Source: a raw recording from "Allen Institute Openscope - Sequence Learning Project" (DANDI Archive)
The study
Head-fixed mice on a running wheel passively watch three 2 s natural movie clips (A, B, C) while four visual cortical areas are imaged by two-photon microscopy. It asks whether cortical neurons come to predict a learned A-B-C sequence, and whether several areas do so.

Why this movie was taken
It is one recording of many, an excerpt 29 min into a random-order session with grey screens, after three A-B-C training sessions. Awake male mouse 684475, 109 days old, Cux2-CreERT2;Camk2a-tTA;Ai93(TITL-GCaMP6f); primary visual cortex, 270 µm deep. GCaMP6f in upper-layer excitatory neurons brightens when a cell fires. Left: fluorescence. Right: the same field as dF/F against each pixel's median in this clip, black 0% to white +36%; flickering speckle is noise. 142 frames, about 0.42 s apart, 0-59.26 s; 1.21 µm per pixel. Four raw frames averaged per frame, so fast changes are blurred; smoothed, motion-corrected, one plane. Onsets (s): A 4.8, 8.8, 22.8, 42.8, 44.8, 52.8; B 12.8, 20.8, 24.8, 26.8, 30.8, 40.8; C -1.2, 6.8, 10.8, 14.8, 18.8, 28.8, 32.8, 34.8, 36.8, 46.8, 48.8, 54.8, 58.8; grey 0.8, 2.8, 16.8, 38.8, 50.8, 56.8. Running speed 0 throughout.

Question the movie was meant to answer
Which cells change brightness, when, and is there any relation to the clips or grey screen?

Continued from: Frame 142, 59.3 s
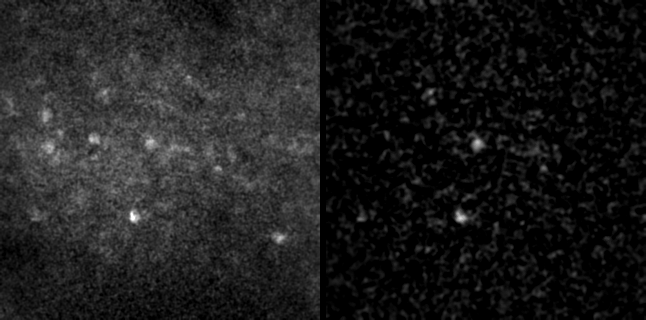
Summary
Excitatory neurons of upper primary visual cortex combine thalamic input, local excitation, inhibition and feedback. When they spike, calcium enters and GCaMP6f brightens. Here visible firing stayed sparse, with never more than a handful of cells raised at once and near-silent spells at 10.9, 25.2-26.9 and 49.6-51.3 s. Silence means no clear bursts: in this mouse line, population imaging misses most isolated spikes (PMC8060029). Most responses lasted a frame or two, but a few cells stayed bright for seconds.

The left cell fired in five of six Bs (13.4, 21.4-22.7, 27.7, 31.1-32.8 and 41.6-42.4 s), but also in Cs at 0.4, 16.0, 29.8, 34.5 and 38.2 s. The small bright cell was active in every grey period, and the lower-right cell began all three of its strong episodes in grey (2.5, 17.7 and 39.5 s). One near-centre neuron rose about half a second into five of six As (9.2, 23.5-24.0, 43.3, 45.4 and 53.4 s). The pair below centre at the ends of the first Cs did not return together; other cells fired late in C at 30.3 and 48.3 s.

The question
The movie answers partly. It shows which cells brighten and when; links to the screen are suggestive. The strongest are the small bright cell with grey, the near-centre neuron with A, the lower-right cell with grey and the left cell with B. None is exclusive. The small cell began rising before grey at 16.4 and 37.8 s and fired in B at 13.9 and 28.2 s; the lower-right cell was silent in one grey period and weak in another; the left cell was silent in the B at 24.8 s. The near-centre neuron also rose more weakly in some Cs, but never clearly after B or grey onsets. With dozens of cells and few repeats, some matches will be chance. One random-order excerpt cannot show sequence prediction.

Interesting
1. Grey firing may not be a stable property. In a random-order excerpt one day earlier, the cell at the lower-right cell's place stayed near baseline through every grey spell, and that at the small cell's place rose clearly in only one. The plane may differ slightly. Slow state changes could mimic offset responses or release from inhibition. Confidence in grey tuning is low; many grey onsets with pupil tracking would test it.

2. The near-centre neuron repeats at nearly the same moment of A, with varying strength. In other work, mouse V1 neurons answer natural movies with brief, well-timed episodes of variable gain (PMC8397750). Confidence is moderate. Many repeats of A after each clip would test it.

3. The left cell dips and re-brightens within B, at 22.3-22.7 s and more weakly at 32.4-32.8 s. The tissue did not dim and recover with it, so two bursts are likely. Strong firing in the Bs at 12.8 and 40.8 s showed no clear second rise, so two-moment tuning has low confidence. Spike recording with B cut or reordered would test it.

